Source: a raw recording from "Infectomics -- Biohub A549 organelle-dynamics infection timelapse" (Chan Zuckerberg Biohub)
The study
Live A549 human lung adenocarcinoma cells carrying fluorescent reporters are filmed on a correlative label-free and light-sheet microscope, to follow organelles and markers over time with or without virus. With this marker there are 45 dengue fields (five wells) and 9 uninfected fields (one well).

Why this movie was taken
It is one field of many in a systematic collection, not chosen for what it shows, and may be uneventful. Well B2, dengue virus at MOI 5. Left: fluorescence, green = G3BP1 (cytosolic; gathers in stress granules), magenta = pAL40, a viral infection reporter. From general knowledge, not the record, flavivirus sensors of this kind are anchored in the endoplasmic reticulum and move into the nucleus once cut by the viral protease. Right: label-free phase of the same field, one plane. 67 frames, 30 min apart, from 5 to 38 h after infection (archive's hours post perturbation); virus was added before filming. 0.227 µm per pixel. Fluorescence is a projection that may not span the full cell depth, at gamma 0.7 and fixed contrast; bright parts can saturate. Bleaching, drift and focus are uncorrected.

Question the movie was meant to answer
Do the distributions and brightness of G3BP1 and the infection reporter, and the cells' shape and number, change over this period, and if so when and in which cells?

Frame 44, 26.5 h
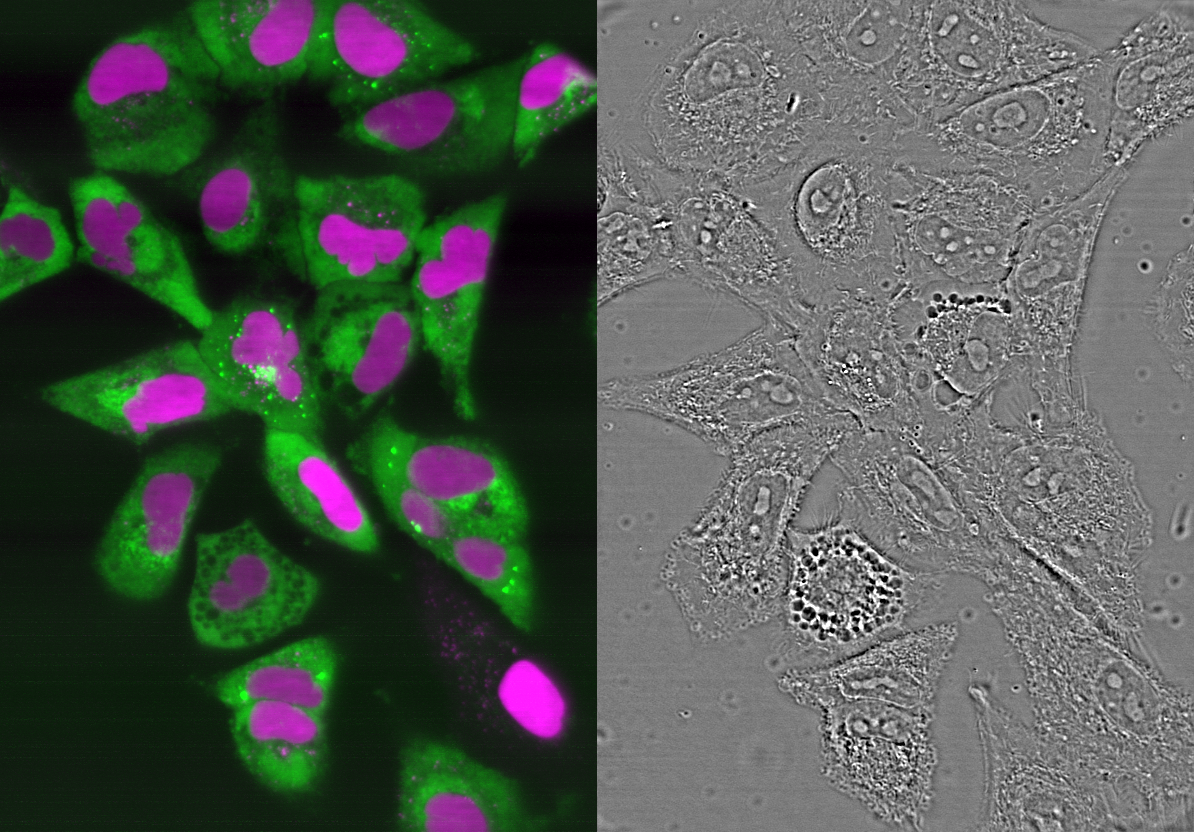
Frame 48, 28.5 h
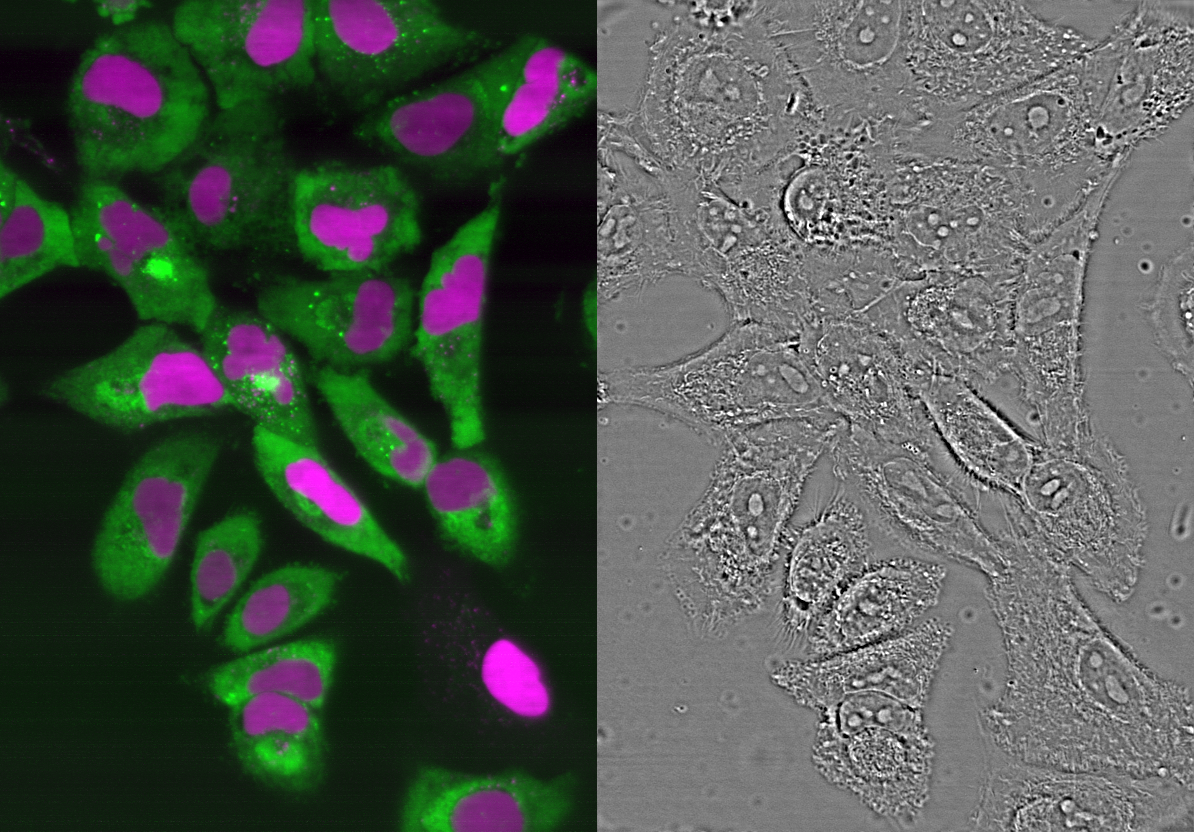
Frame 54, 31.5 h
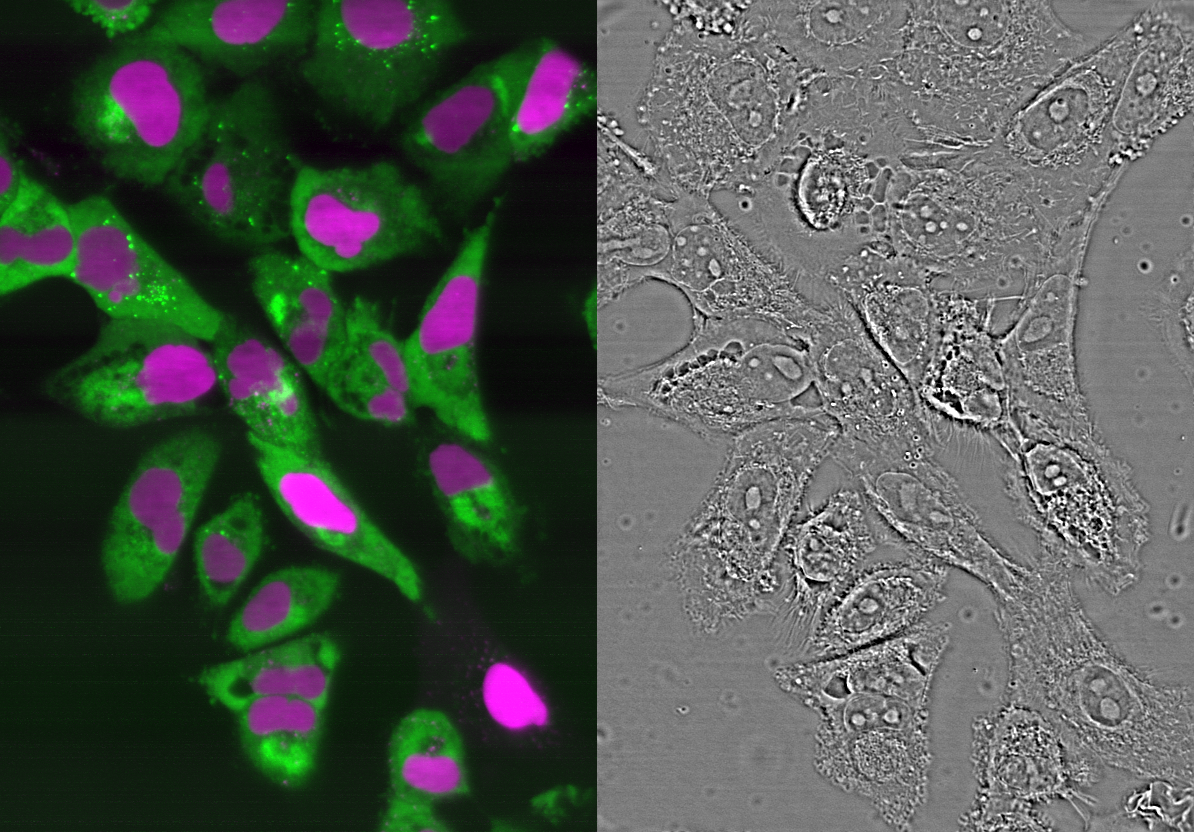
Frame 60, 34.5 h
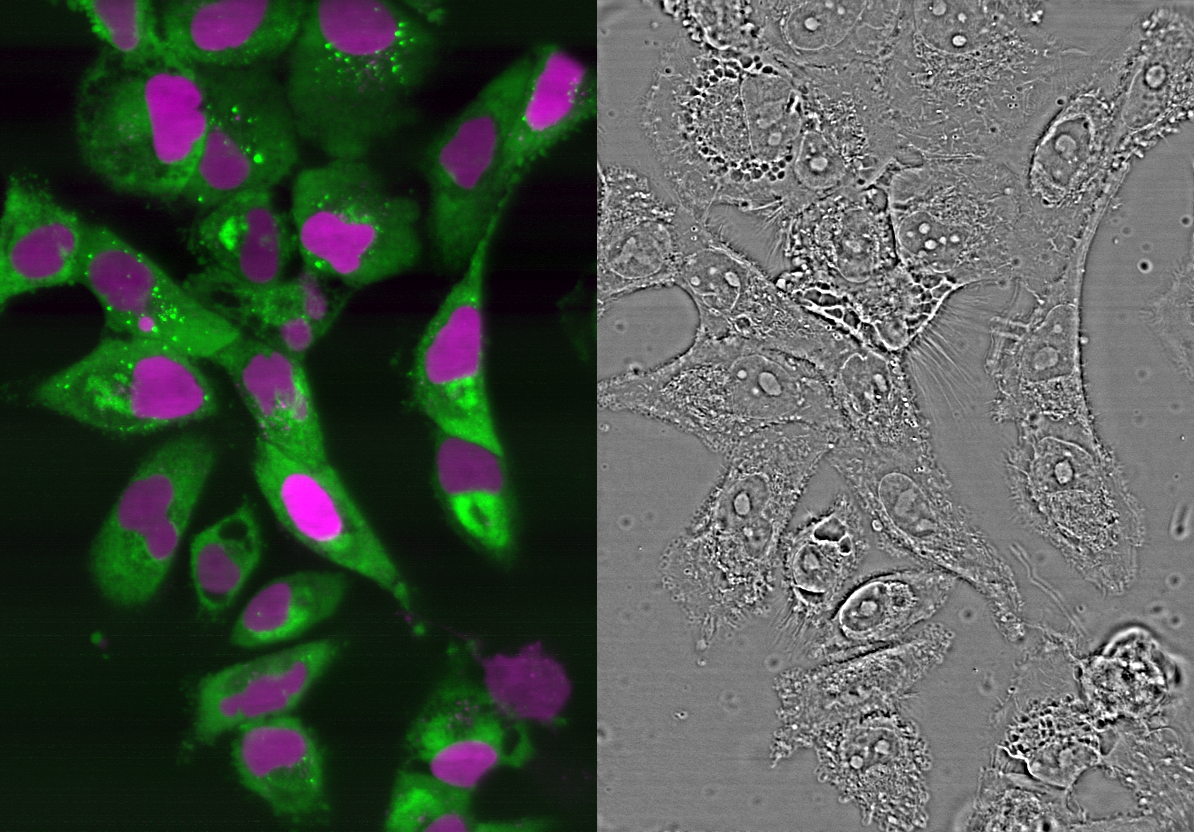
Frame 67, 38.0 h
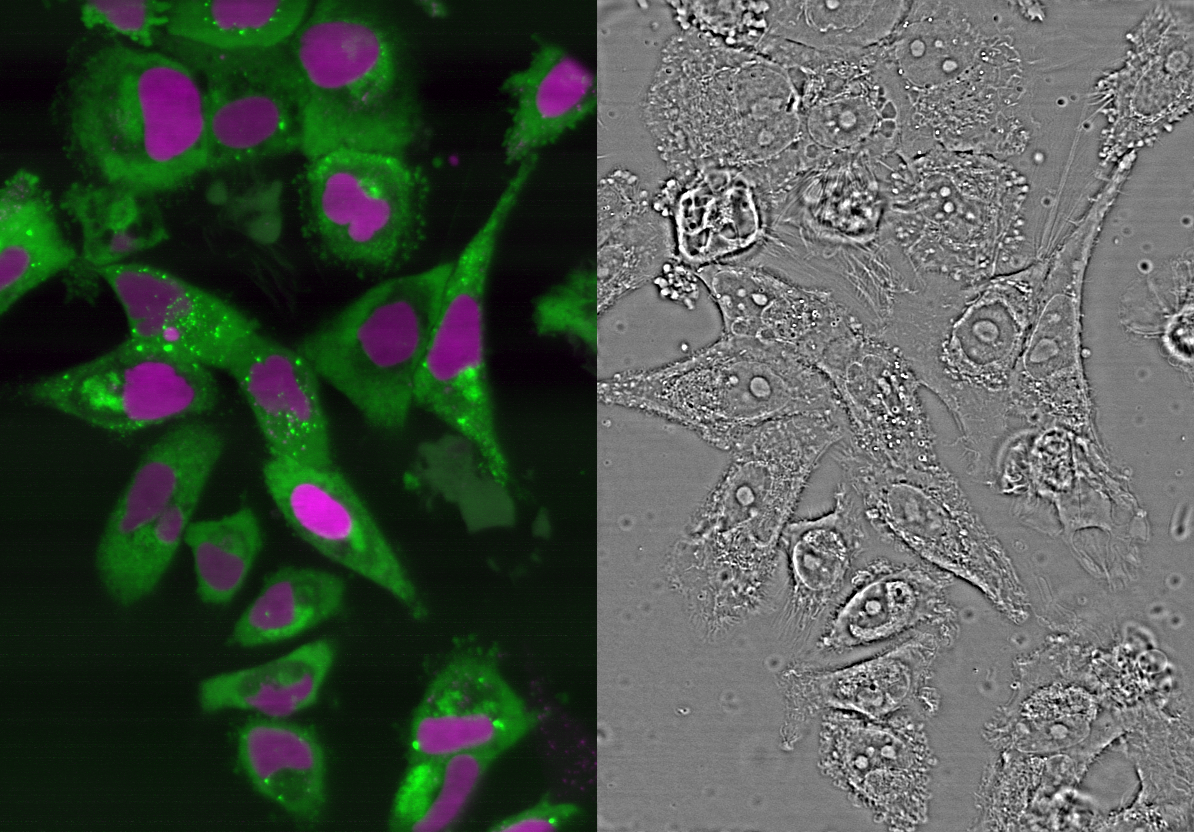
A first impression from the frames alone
A compact juxtanuclear G3BP1 body breaks into many foci and gathers again. Seen: the left cell has one bright body at 28.5 h, a speckled patch at 29.5 h and discrete foci by 31 h; these bunch up at 37.0 h and spread again by 38.0 h. The daughter's cluster likewise becomes separate foci at 35-36 h. Known: liquid condensates left alone coarsen or dissolve, and do not normally split into many bodies. Inference: motors may carry small granules to and from the centrosome, or a membrane scaffold may gather and release them. This would be a step separate from condensation.

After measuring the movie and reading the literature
A G3BP1 cloud by the nucleus empties, refills
In two dengue-infected cells a bright cloud of the stress-granule protein G3BP1 beside the nucleus lost most of its signal within one half-hour step without its small dots gaining any, and it formed again or had formed twice; this argues that it did not simply break into the dots.

Tests that would settle this could not be run: minute-scale imaging, an ER, dsRNA or centrosome marker, 3D volumes and drug treatments. What follows rests on 3 discharges in 2 cells.

The first reader saw a compact G3BP1 body beside the nucleus break into foci and gather again. The sequence of appearances is real; 'break' is not supported.

In the left lobed-nucleus cell, a daughter of a division at about 25 h, a haze becomes a bright patch at 28.0-28.5 h and is a dim speckle at 29.0 h. If it had split, its signal should reappear in foci. Juxtanuclear excess falls from 1806 to 126 while the foci part stays at 144 and 139, then rises slowly to 353 by 31.5 h. Cytosol, 226 while the patch is bright, returns to 301, and whole-cell signal is kept within about 11%. The simplest reading is return to solution, followed by separate growth of foci in the same place. The patch refills by 37.5 h and empties by 38.0 h.

An A2 cell, in another well, repeats the loss between 32.0 and 32.5 h: diffuse excess 1062 to 50, foci unchanged at 155, cytosol 181 to 237, then rebuilding by 37 h.

Several measurements speak against a tidy exchange. At the second discharge cytosol barely recovers and whole-cell signal drops 13%. The daughter of the puncta-rich cell swaps haze for foci at 35.0 h, but it spreads at once and its cytosol reference falls. A fourth cell forms foci first and a patch later, with no fall in cytosol. The diffuse measure once reads 607 with no patch visible, so only the large drops count. The A2 cell loses large vacuoles in the same frame, and its foci dim one frame later.

Could the processing have made this? Gamma and saturation cannot create the 93% loss; saturation hides part of the peak. Projection and cell height could produce some of the change, and I leave them 20%. Sampling every 30 min cannot exclude splitting followed by dissolution.

No clear case was found in A3, B1 or the uninfected A1 field, but only selected tracks were inspected; frequency and virus dependence are unknown.

The zone's identity is inferred. The nearest paper opened, PMC10754076, shows flavivirus ER clusters converging by the nucleus; G3BP1 is found with Zika replication membranes. So the reader's scaffold that loads and releases is plausible; motors carrying intact granules fit poorly. That condensates do not normally split is too strong, since ER tubules mark stress-granule fission.

What is left as new is fast emptying and refilling of a juxtanuclear G3BP1 zone in live dengue-infected cells, not found in the papers searched. Rapid stress-granule dissolution is ordinary, so interest is modest.

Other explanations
1. Change of cell height, shape or focus in a projection, about 20%. For: fluorescence is a projection; the daughter spreads as its haze goes; the A2 cell loses vacuoles at the same frame; whole-cell total changes 13% at the second discharge. Against: patch reaches about 4 times cytosol while foci stay sharp, and at the first discharge cytosol changes the opposite way with a flat field median.
2. Motor-driven dispersal of intact granules (reader's idea), about 12%. For: SGs move on microtubules, and dynein and kinesin act in assembly and disassembly. Against: dispersal should conserve focal signal, and nearby focal excess does not rise. Caveat: foci leaving the roughly 5.5-6 µm ROI, or too dim to resolve, would be missed.
3. Fission of one condensate at ER contacts, about 10%. For: published for stress granules. Against: same missing foci signal.
4. Bleed-through of pAL40, under 3%: patch absent in magenta (ROI red 23.0, 23.6, 23.6).

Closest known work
Nearest opened: PMC10754076 (passages). Live ZIKV (DENV in supplement) replication compartments; ER clusters grow, merge and converge by the nucleus, independently of microtubules and actin. Same: place and gathering. Differs: ER marker; no G3BP1 and no rapid emptying in the passages read. Left as new: fast loss and refilling of G3BP1 at a juxtanuclear zone in live dengue-infected cells.
PMC6613768 (opened, passages): fixed ZIKV-infected Huh7; G3BP1 with replication complexes and E. Same: G3BP1 at flavivirus membranes. Differs: no dynamics.
PMC10088059 (opened, passages): ER tubules mark P-body and stress-granule fission. Same: RNP bodies divide. Differs: small granules; no infection in the passages read.
PMC3132543 (opened, passages): review of microtubules and motors in SG gathering and disassembly. Same: juxtanuclear gathering. Differs: mainly drug or stress induced.
PMC13336449 (opened, passages): flavivirus sfRNA condensates about 1 µm with G3BP1. Same: foci in infected cells. Differs: no live gather-release cycle in passages read.
PMC8857493 (not opened; abstract opening only): flavivirus uses VCP-NPL4 to disassemble stress granules. Same: disassembly. Differs: JEV; no juxtanuclear patch in the opening.
Oscillating stress granules in hepatitis C infected cells are recalled from memory; searches 25 and 36 did not return that paper, so it is a lead only.

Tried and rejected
An automatic spot-following ROI slid onto the nuclear edge in frames 50-60 and was replaced by hand-placed centres; a first version printed nothing. A loose patch detector was dominated by cell edges and neighbours, with many hits in the control. A stricter one gave 293, 323, 345 and 389 hits in dengue movies against 195 in the control; it mixes stress granules, edges and patches, so it is not evidence. Tracks inspected from A3 and B1 were mostly large granules. Vacuole collapse as a general trigger: coincident in the A2 cell, but no vacuoles seen in the main cell.

